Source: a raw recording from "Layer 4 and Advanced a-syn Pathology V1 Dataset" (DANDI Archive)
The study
Alpha-synuclein preformed fibrils, which seed Lewy-like aggregates, were injected into mouse primary visual cortex (V1). Neuronal calcium was then imaged in vivo, in layer 4 at 3-6 months after injection and, in another mouse line, at a later stage of pathology.

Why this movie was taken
It is one of many runs, visual stimulation or spontaneous, collected to follow activity over months; it was not chosen for its content. Live Scnn1a-Cre:GCaMP8s mouse 1302, V1, 3 months after injection; the file does not say whether fibrils or control were injected. Two-photon imaging of GCaMP8s, mainly in layer 4 excitatory neurons: brighter when they fire; aggregates are not labelled. The run is labelled DG, read as drifting gratings; stimulus times are not stored. Left: fluorescence, fixed contrast. Right: same field, dF/F over each pixel's 30th percentile in this clip, 0% (black) to +154% (white); fine speckle is noise, embossed edges are tissue motion. Raw rate 10 Hz, 4 frames averaged (0.4 s per movie frame), 0-59.6 s, raw frames 137-736 of 1500. Rigidly aligned and smoothed; brief events are blurred. Scale not recorded; the view may be rotated or mirrored.

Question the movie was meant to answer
Which labelled cells, if any, change in brightness during the run, when, and are the changes shared or separate?

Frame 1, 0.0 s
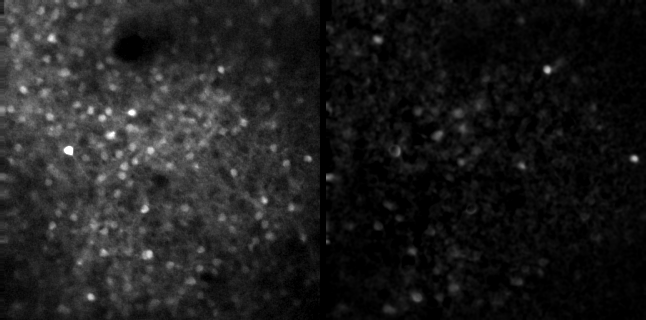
Layer 4 excitatory neurons are the main thalamic input stage of V1: they receive visual drive from the lateral geniculate nucleus, amplify it through connections with each other under local inhibition, and pass it mainly to layer 2/3. When one fires, calcium enters through voltage-gated channels and binds GCaMP8s, so its soma brightens, then fades over a fraction of a second or longer as calcium is cleared. In other work, fibrils recruit endogenous alpha-synuclein, largely a presynaptic protein, into aggregates that can disturb transmission and excitability. This run probes activity at three months, probably during gratings, but this mouse's treatment is unknown.

At this moment activity is sparse. Many somata are visible amid diffuse signal from dendrites and axons, yet only a few stand well above their own baselines, most clearly one neuron to the side of the large dark gap, probably a blood vessel, and another near the field's edge. A looser scatter of cells is weakly raised, either firing a little or still decaying from earlier spikes. The brightest soma shows only a motion-edged rim in dF/F, so its brightness reflects high expression or sustained calcium rather than a fresh transient. Neuropil is quiet, with no sign of population-wide drive.

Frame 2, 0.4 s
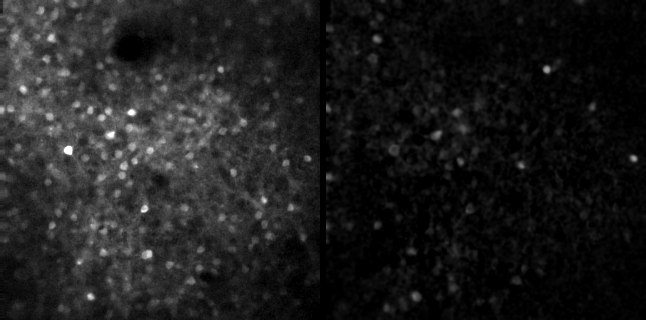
The same small, scattered set of neurons stays active, and the network gains no clear new event. The neuron beside the probable vessel, the one near the field's edge and the elongated soma in the dense central cluster remain raised after 0.4 s. GCaMP8s signal from a brief burst can fade substantially over such an interval, so these cells are probably still spiking or clearing a large earlier calcium load; averaging cannot separate the two. A few weaker cells have dimmed, including one in the central cluster, while a faint ring-shaped soma appears near the already raised cell toward the upper corner, too weak to call a response. Neighbouring cells therefore change separately, and neuropil stays low, arguing against a shared stimulus onset here.

The brightest soma's one-sided rim is now a more even ring. That still fits residual motion or focus shift, though a small cytoplasmic calcium rise around a GCaMP-poor nucleus is possible.

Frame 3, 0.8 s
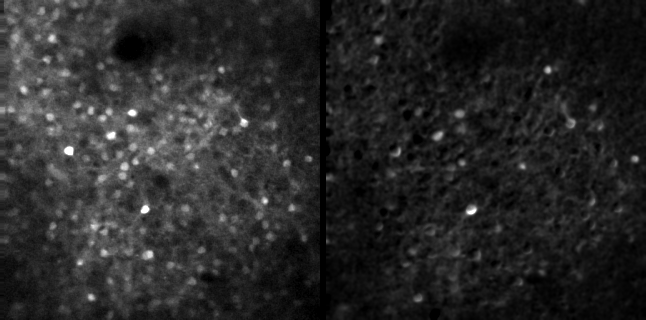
Two neurons probably begin new, separate calcium responses. The soma below the central cluster, a faint ring 0.4 s ago, now brightens strongly across its whole body, as expected if a burst of spikes opened voltage-gated calcium channels and GCaMP8s bound the incoming calcium. A second cell, toward the side of the field with the near-edge active neuron, rises from baseline together with a process, probably a proximal dendrite. Calcium could enter it through back-propagating spikes or local synaptic input.

Diffuse signal also steps up by roughly 12% across the whole field. Broad synaptic input or arousal could raise calcium in many thin processes at once, but the tissue shifts in the same step and embosses many somata; in other work, axial shifts of a few micrometres change the brightness of thin structures without any activity [PMC7318612]. Part of both somatic rises may therefore be movement, though the first is too large and too filled to be an edge effect alone. The brightest soma shows only a crescent, favouring motion over calcium entry. The neuron beside the probable vessel, the near-edge cell and the elongated central cell stay raised; allowing for the field-wide step, none clearly gains or loses activity.

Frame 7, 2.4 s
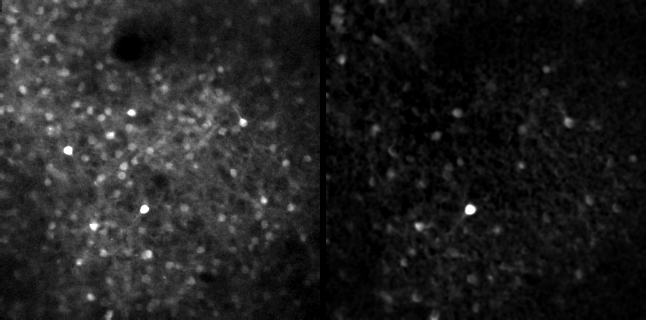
The neuron below the central cluster is in a sustained response: its soma fills by 1.2 s and stays at the display ceiling through 2.4 s, which confirms real calcium entry rather than a motion edge. Two-photon averages this long suggest repeated spiking, though slow clearance of a large calcium load could contribute, and the ceiling hides any peak or decline. A thin process, probably a proximal dendrite, lights up with the soma and then fades while the soma stays bright. Calcium probably entered with back-propagating spikes and cleared faster there, as thin processes have more membrane for their volume.

A neighbour on that process's side starts later, near 1.6 s, and strengthens by 2.4 s. The lag could reflect different inputs or tuning; it does not show that one cell drives the other. The process-bearing neuron nearer the edge now has a filled soma, making genuine activity more likely there. Meanwhile the elongated central cell and the cell near the vessel fade, and neuropil darkens slightly, so responses remain separate.

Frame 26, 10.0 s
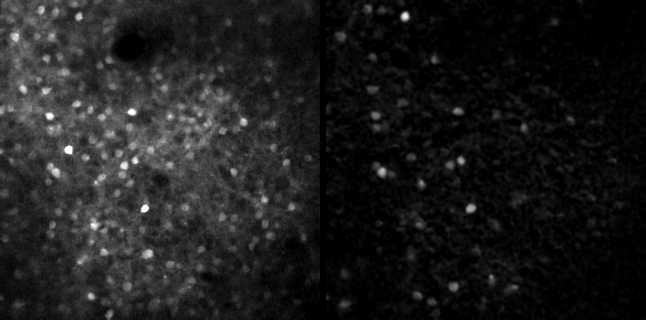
Layer 4 activity passes from one small group of neurons to another. The neuron below the central cluster stays near the display ceiling to about 4.4 s, then declines over some 3 s to a low near 7.6 s. GCaMP8s itself falls much faster after activity stops [PMC10060165], so its firing probably tapered rather than ended at once. A partial rise from 8.8 s suggests a little renewed spiking. Its later-starting neighbour and the process-bearing cell have also faded.

Meanwhile, by 4.8 s a central-cluster neuron and one of two touching somata on the brightest soma's side of the field brighten; the second soma joins by about 6.0 s but fades sooner, so the pair is not just one cell's signal spreading. A neuron above the brightest soma joins at 6.0 s and stays raised. Overlapping thalamic or recurrent input could recruit such cells. Another neuron, on that side beyond the vessel, builds from 5.2 s and is still bright at 10.0 s, as the pair and central cell decline.

This turnover would fit differently tuned cells answering successive gratings, but spontaneous activity could produce it too. Neuropil shows no matching rise, so recruitment remains local and partial.

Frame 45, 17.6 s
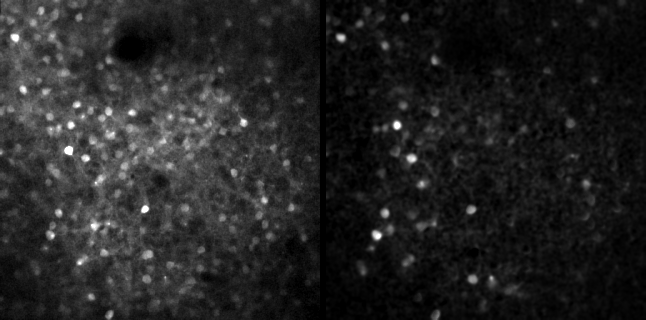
Activity turns over again, and by 17.6 s it is concentrated on the brightest soma's side of the field. The touching pair and the central cells fade by about 12.0 s, but the pair's slower cell fires a second, weaker bout at 12.8-14.0 s. The neuron beyond the vessel stays active to about 13 s before declining. A corner neuron on that side rises from 10.4 s, then steps up to the display ceiling at 13.6-16.8 s, suggesting faster spiking. Across the field, the process-bearing neuron is active again at 12.4-14.4 s; back-propagating spikes probably carried calcium into its dendrite.

Near the brightest soma, one neighbour climbs from 12.4 s to near the ceiling by 14.8 s. Three other cells, a second neighbour, a soma farther below and the cell beside that one, surge later but almost together, at 16.4-16.8 s, and strengthen by 17.6 s. Partly shared input could explain this close start, yet the earlier neighbour shows that proximity does not enforce synchrony. The neuron below the central cluster dips at 13.2-13.6 s and rebounds to a peak near 14.8 s, indicating separate bouts of firing.

Neuropil rises faintly at 17.6 s, slightly more around the central cluster. Broader synaptic input or arousal could do this, as could a focus shift.

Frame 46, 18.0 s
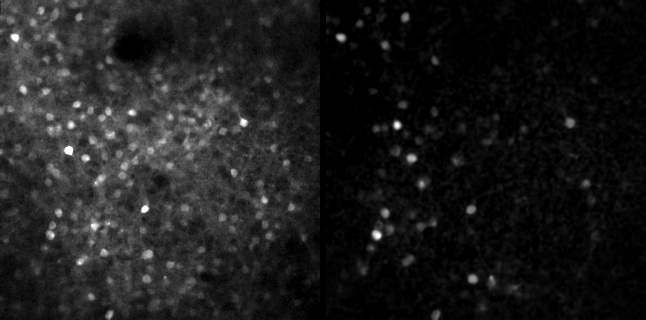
Layer 4's diffuse signal falls back within 0.4 s, while most of the active neurons hold their calcium. Many thin axons and dendrites that were briefly raised together could have cleared it this quickly. The field keeps its lateral position through the fall, so sideways motion does not explain it, but a passing change of depth could; the rise at 17.6 s is therefore weak evidence for broad input or arousal.

The neighbour of the brightest soma that rose first stays near the display ceiling, as does the lowest bright cell on that side, so both are probably still spiking or clearing a large load. The later-surging neighbour dims modestly, consistent with its burst slowing.

Across the field, the process-bearing neuron strengthens again as others hold or fade, and its thin process is faintly visible, probably calcium carried into the dendrite by back-propagating spikes. The neuron beyond the vessel also brightens slightly. Recruitment remains cell by cell.

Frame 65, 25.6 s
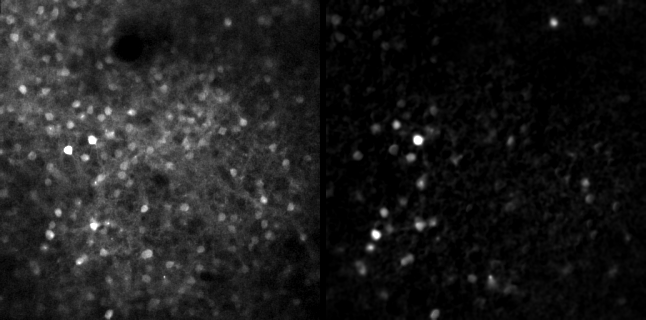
Layer 4 adds a strong, sustained responder: a third neighbour of the brightest soma, only faintly raised at 19.2 s, climbs from 19.6 s to the display ceiling by 20.4 s and stays there through 25.6 s. Calcium clearance alone would be unlikely to hold it at the ceiling for over 5 s, so it is probably firing repeatedly. A faint process beside it from 20.4 s may be its dendrite carrying calcium from back-propagating spikes.

Other neurons follow their own timing. The neuron below the central cluster fades by 20.0 s, while the process-bearing cell across the field fluctuates at a low level until about 23 s. A corner neuron peaks at 20.0-20.4 s and fades over the next 3-4 s, while one across from the vessel builds from 22.0 s and peaks near 24.8 s. Lower down, a soma with a thin process strengthens late, as does a small neighbour of the persistently bright lowest cell.

Neuropil is low across the field from 18.4 to 19.2 s, jumps at 19.6 s and falls again within about 0.8 s. Such brief field-wide swings fit a focus shift better than network-wide silencing and rebound. Successive gratings could select these cells, but spontaneous firing remains possible.

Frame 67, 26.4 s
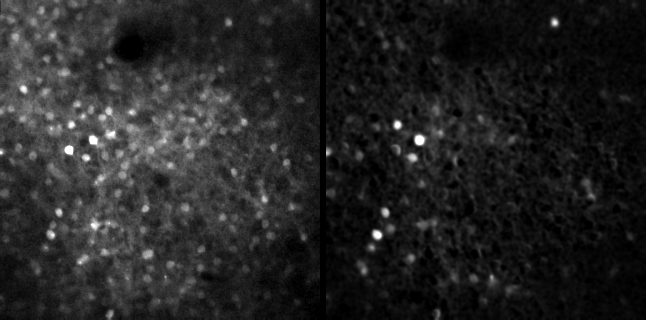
Layer 4 keeps its sustained responders while diffuse signal rises abruptly around them. Little changes until 26.0 s; by 26.4 s neuropil brightens across much of the field, which could mean broader synaptic input or arousal engaging many thin processes. But fine processes blur and many somata become dark holes or one-sided rims, so the tissue also shifted, probably partly in depth, perhaps because the mouse moved. The rise is therefore not secure evidence for a shared response.

The third neighbour of the brightest soma stays at the display ceiling, consistent with continued firing, and two other neighbours brighten as filled somata. They may have fired a new burst together, although refocusing could add to both. The process-bearing soma lower down and the small neighbour of the lowest bright cell dim at the same step; calcium clearance or loss of focus could explain this. A bright soma at the field's edge may simply have moved into view.

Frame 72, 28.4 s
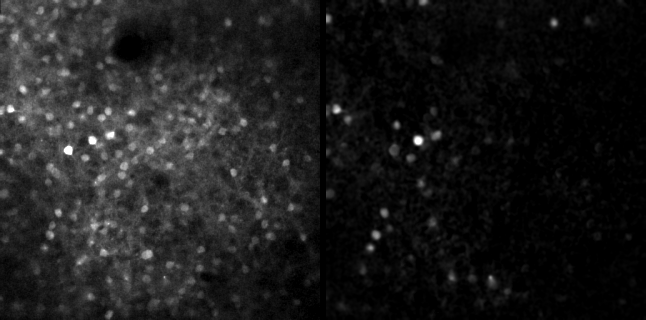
Layer 4 settles back into cell-by-cell recruitment. Neuropil dims and somata regain filled outlines by 26.8 s, so tissue or focus shift probably caused much of the 26.4 s rise. The two neighbours of the brightest soma that had brightened drop back at that step; one stays moderately raised to 28.0 s and the other weakly, fitting either refocusing or a brief burst being cleared. The third neighbour stays at the display ceiling, now for about 8 s, so it is probably still spiking. The elongated central-cluster neuron, active at the start of the run and then silent for about 20 s, rises again at 26.8 s and holds.

New activity begins in two adjacent neurons toward the field's edge: one is clearly up at 27.6 s, then the other overtakes it and nears the ceiling at 28.0 s. The slight stagger could reflect partly shared input arriving at cells with different drive or threshold. Lower down, the lowest group gradually dims, consistent with slowing spikes and calcium clearance.

The brightest soma now shows a weak, filled signal rather than a rim, so a small genuine calcium rise is more plausible than before.

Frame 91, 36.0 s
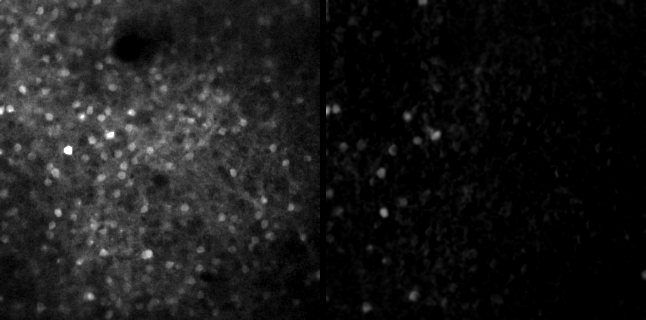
Layer 4 hands activity to a new set of neurons while its longest responder finally winds down. The third neighbour of the brightest soma stays near the display ceiling to about 30.0 s, then declines in steps through 36.0 s. After visual responses end, GCaMP8s typically halves within a few tenths of a second [PMC10060165], so firing probably tapered rather than stopped. The lowest group mostly fades too, but the neuron just above it peaks at 34.4 s. A soma cut by the field's edge rises at 28.8 s and stays raised.

Below the brightest soma, the slower cell of the touching pair fires again in successive bouts from 28.8 s, peaking at 32.8 and 34.4 s, while its partner stays weak. Two cells beside it rise at 31.6 s and fade over 1-2 s, consistent with brief bursts. The elongated central-cluster neuron rebounds at 31.6 s. A cell above the brightest soma joins at 34.0 s, just as neuropil lifts in a faint patch beside the vessel that lasts to about 35.2 s. Shared synaptic input could explain this step, but the tissue also shifts slightly and neuropil had just dimmed field-wide, so focus may contribute.

The brightest soma's weak signal alternates between filled and crescent, leaving a genuine calcium rise unsettled.

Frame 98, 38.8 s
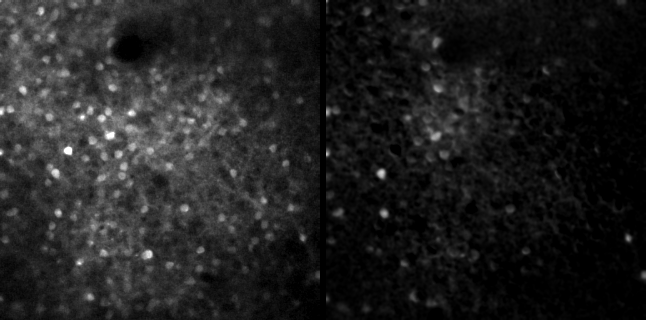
Layer 4 shows its clearest shared, local response so far. Neuropil stays low through 37.6 s, then by 38.0 s brightens as a diffuse patch beside the vessel, in largely the same territory as the fainter patch near 34 s, and persists through 38.8 s, while several somata within and around it rise. Diffuse signal recovers across the whole field in the same step, but the patch stands well above that change and its somata stay filled, so thalamic or recurrent input engaging many thin processes is more plausible than in earlier field-wide rises. A grating onset or spontaneous local activity could produce it, though uneven focus drift remains possible. By 38.8 s, dark holes and rims spread across the field, and the brightest soma becomes a hole, so tissue motion adds to the later signal.

The slower cell of the touching pair, just below the brightest soma, responds separately: it nears the display ceiling by 36.4 s, before the patch, and eases from 38.4 s. Its smaller neighbour rises by 36.8 s and fades. Across the field, a soma and thin process light up at 38.4 s; the process then fades faster, as expected if back-propagating spikes brought calcium into a dendrite.

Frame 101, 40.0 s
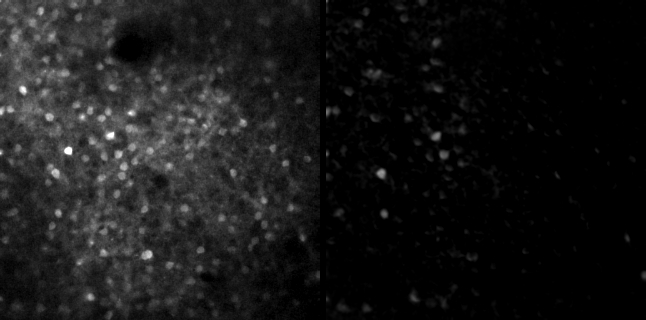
Layer 4's local response winds down, while a few of its neurons keep their calcium. The diffuse patch beside the vessel weakens from 38.8 to 39.6 s, before neuropil darkens across the whole field at 40.0 s. That local fade fits calcium clearing from many thin processes as shared input ends. The last, field-wide drop, with fewer rims and a dimmer brightest soma, more likely reflects a tissue or focus change, so it does not show network-wide silencing.

Somata outlast the patch unequally. The bright central-cluster neuron eases but stays well raised and a neighbour just below it holds, suggesting continued spiking, while the cell at the vessel's edge, which peaks at 39.2 s, and one between them decline, consistent with clearance. The neuron below the brightest soma dips at 39.6 s and rises again at 40.0 s, possibly starting another bout, although outlines shift at the same step.

Away from the patch, a small group of touching somata and another nearby cell become faintly raised from 39.6 s, possibly starting to fire, though refocusing could contribute.

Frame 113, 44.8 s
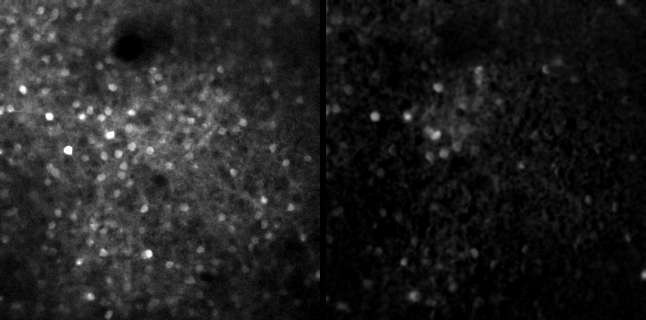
Layer 4 appears to repeat its local, shared response beside the vessel. The central-cluster neuron fades by 42.0 s but climbs again by 42.8 s, together with a cell between it and a neighbour above the brightest soma. A faint patch follows from 44.0 s and is strongest at 44.8 s, when adjacent somata are raised within and around it. Return to overlapping neurons and territory, about 6-7 s after the 38.0 s onset, strengthens the case for common thalamic or recurrent input, here with two somata leading the diffuse signal by over a second. The glow now also spreads along the vessel's side of the field. A repeated grating could drive it, but so could spontaneous activity. The brightest soma dims by about a quarter at 42.4 s and recovers by 44.0 s, so a depth change may contribute.

Other neurons keep separate timing. The slower cell of the touching pair is near the display ceiling at 40.4-41.6 s, a new bout, then fades almost fully by 44.8 s as calcium clears. The neighbour above the brightest soma rises by 40.8 s, peaks at 41.2 s and stays up, suggesting continued spiking.

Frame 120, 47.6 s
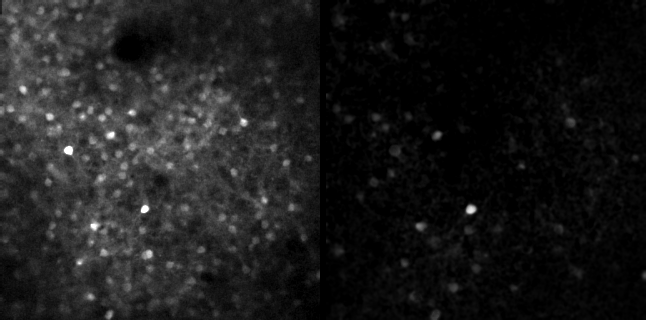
Layer 4's second clear shared response ends, and firing moves to the neuron below the central cluster, the same cell that responded for several seconds early in the run. The diffuse patch beside the vessel persists at 45.2 s, weakens by 45.6 s and is gone by 46.4 s, while its lower somata fade almost completely. The central-cluster neuron stays raised through 47.6 s, so, as after the 38 s patch, some somata outlast the glow, through extra spiking or slower clearance. Motion rims appear from 45.6 s, so focus may have hastened the apparent fade.

The neuron below is only a rim at 45.6 s, but fills to the display ceiling by 46.8 s and stays near it through 47.6 s, consistent with repeated spiking. Its neighbour rises more weakly and becomes clear by 47.6 s. The two followed the same order early in the run, which partly shared input with different drive could explain. Across the field, the process-bearing neuron peaks at 46.4 s and then decays, and the neuron beyond the vessel is briefly active near 45.6 s, so timing again differs between cells.

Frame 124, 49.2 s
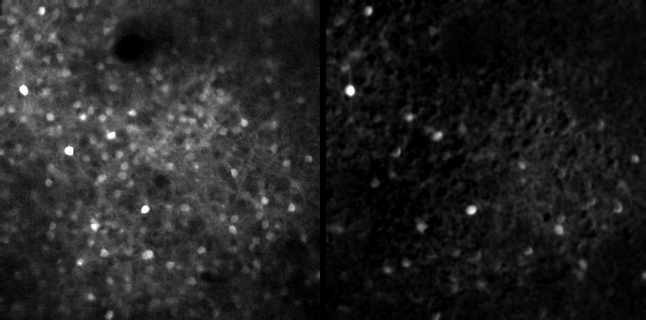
Layer 4 recruits several neurons in succession while the one below the central cluster stays near the display ceiling, as it has since 46.4 s, so it is probably still spiking. Across the field from it, a soma and thin process light up abruptly at 48.0 s; the process fades by 48.4 s while the soma decays more slowly to 49.2 s. That fits a brief burst whose back-propagating spikes carried calcium into a dendrite that then cleared it faster.

Near the field's edge, on the brightest soma's side, another neuron surges at 48.4 s and holds at the ceiling from 48.8 s, and a corner cell rises with it. The central-cluster neuron dims at 48.0 s, then recovers by 48.8 s as a neighbour joins, suggesting renewed spiking, perhaps through partly shared input.

Neuropil brightens diffusely across from these cells at 49.2 s, but embossed rims and dark somata accompany it, so tissue or focus shift could explain this rise as readily as shared synaptic drive.

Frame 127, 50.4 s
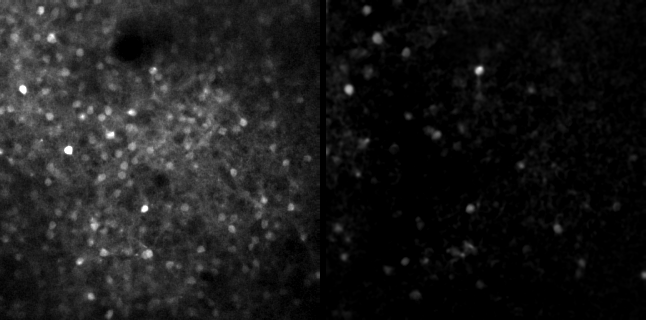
Layer 4 passes activity from its sustained responder to new neurons near the vessel and in the corner on the brightest soma's side. The neuron below the central cluster drops from the display ceiling at 49.6 s and keeps dimming, so its firing probably slowed and clearance took over. The neuron near the field's edge fades later, mainly at 50.0-50.4 s.

Two corner cells become clearly raised by 50.0 s and hold. A neuron at the vessel's near side is faint at 50.0 s, then surges at 50.4 s with a thin process, fitting a burst whose back-propagating spikes carried calcium into a dendrite. Lower down, branching processes beside a bright soma light up from 50.0 s while that soma barely changes; local dendritic input is possible, but they may belong to another cell.

Neuropil falls as the embossed rims disappear, which favours a tissue or focus shift over shared drive for the 49.2 s rise.

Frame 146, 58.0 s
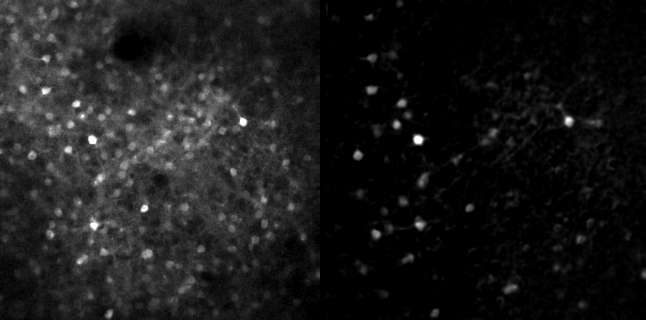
Layer 4 passes through a quiet spell, then recruits a loose group around the brightest soma. The neuron at the vessel's near side fades by 51.6 s and is almost gone at 52.8 s, confirming a brief burst. Across the field, the process-bearing neuron fires strongly at 51.2-52.4 s, falls by 52.8 s and rises again near 54.4 s and at 57.2-58.0 s, fitting separate bouts with calcium entering a dendrite. Neuropil drops about 16% across the field between 51.2 and 52.8 s as the image shifts, so a depth change may exaggerate the quiet.

A lower neuron rises by 52.0 s and stays raised. The third neighbour of the brightest soma starts at 54.4 s, pauses and reaches the display ceiling by 57.2 s, while several nearby somata strengthen by different amounts, mostly from 56.0 s. Overlapping thalamic or recurrent input could recruit them, with a grating or spontaneous activity as the trigger.

The tissue image changes most at 56.0 s, so refocusing may add to this recruitment. The brightest soma dims progressively from 52.0 s, by about a third at 58.0 s, more than most bright somata. Its sustained calcium could have fallen, or it could lie where depth matters most. Oblique thin processes also appear, as either active neurites or refocused ones.

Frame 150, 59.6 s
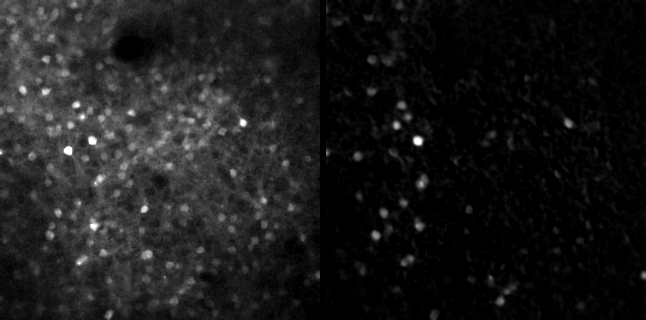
Layer 4's last loose group persists while the brightest soma recovers. That soma is still dim at 58.4 s and regains nearly all its lost fluorescence within 0.4 s at 58.8 s. Other bright somata hardly change at this step and the tissue image stays well matched, so a whole-field return of depth does not readily explain it. Its slow fall and abrupt recovery would fit a cell that had paused and resumed tonic firing, although a very local depth effect remains possible; it shows almost no dF/F rise because it only returns to its usual level. The third neighbour stays near the display ceiling through 59.6 s, probably still spiking, and several cells around and below hold moderate signals, so some of the group's firing is real. Another neighbour fades steadily from 58.4 s, as calcium clearance would allow.

The oblique processes vanish by 58.4 s and differently oriented ones appear as the image shifts, favouring refocused neurites over active ones. Across the field, the process-bearing neuron decays and its process is almost gone by 59.2 s, consistent with faster clearance in a thin dendrite.

Neuropil ends low. Over this run, activity was mostly cell by cell, with two likely shared local responses and a fainter earlier one; neither their trigger nor any fibril effect can be identified here.

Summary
Layer 4 excitatory neurons receive thalamic input, amplify it through recurrent connections under local inhibition and pass it on; firing admits calcium, which GCaMP8s reports. Here a small, changing minority of neurons was active at a time.

A neuron below the central cluster responded from 0.8 s, stayed near the display ceiling to about 4.4 s and tapered by 7.6 s. Firing then passed through other small groups, concentrating near the brightest soma by 17.6 s, when three cells had surged together at 16.4-16.8 s. One neighbour of that soma stayed near the ceiling from 20.4 to about 30.0 s, probably by repeated spiking, then declined. One of two touching somata, active at 4.8-10 s, fired again in bouts from 28.8 to about 43 s. Neurons beside the vessel rose with a local neuropil patch at 38.0-39.6 s and again around 44.0-45.6 s, after a fainter patch at 34.0-35.2 s, suggesting common input. The neuron below the central cluster was bright again at 46.4-49.2 s. After a quiet spell, a loose group around the brightest soma rose from 54.4 s and partly persisted to 59.6 s. Some process-bearing somata outlasted their processes, consistent with faster dendritic clearance.

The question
The movie answers this partly. At least 50 somata brighten clearly above their surroundings, mostly separately: different cells stand out at 0.0, 17.6, 28.4, 47.6 and 59.6 s, and neighbours often start or stop at different times. The best shared changes are the local patches near 38.0-38.8 and 44.8-45.2 s, whose active cells overlap more than expected by chance. A spontaneous run of this mouse three months later shows a comparable local cluster of somata and neuropil beside a similar vessel, so such events do not require a grating. Field-wide neuropil rises at 0.8, 26.4 and 49.2 s are not secure, because tissue shifts accompany them. The brightest soma shows no large transient above its usual level, but it dims by about a quarter near 42.4 s and a third by 58.4 s and recovers each time. Averaging blurs exact onsets, the display ceiling hides peaks, and focus shifts could create or mask weak responses. Without stimulus times or treatment, neither visual responses nor fibril effects can be identified.

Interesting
1. Partial recurrence of an active set. The cells active near 25 s, around and below the brightest soma, are largely active again near 59 s, more than time-shifted traces predict; the set at 17.6 s overlaps less convincingly. They could share tuning, which is weakly clustered among nearby neurons of mouse V1 in other work [PMC4974656], or recurrent connections. Confidence is moderate for recurrence, low for an ensemble. Test over longer recordings after depth correction, with stimulus times and spontaneous runs.

2. Long responses. Some neurons stay near the ceiling for several seconds, one for about 10 s, whereas GCaMP8s typically halves within a few tenths of a second after visual responses end [PMC10060165]. Prolonged drive, weak inhibition or slow calcium clearance could explain this. Confidence is high that calcium stays raised, low about why. Test with targeted recordings during imaging, then compare fibril and control mice.

3. A persistently bright soma that dims slowly and recovers. It could have high GCaMP expression, altered calcium handling or nearly constant firing that pauses; the recovery at 58.8 s takes 0.4 s while other bright somata hardly change, but its clipped fluorescence and local depth effects leave this open. Confidence is high for the brightness, low for the cause. Test with a calcium-independent reference fluorophore, targeted recording and later phospho-synuclein staining of the same cell.

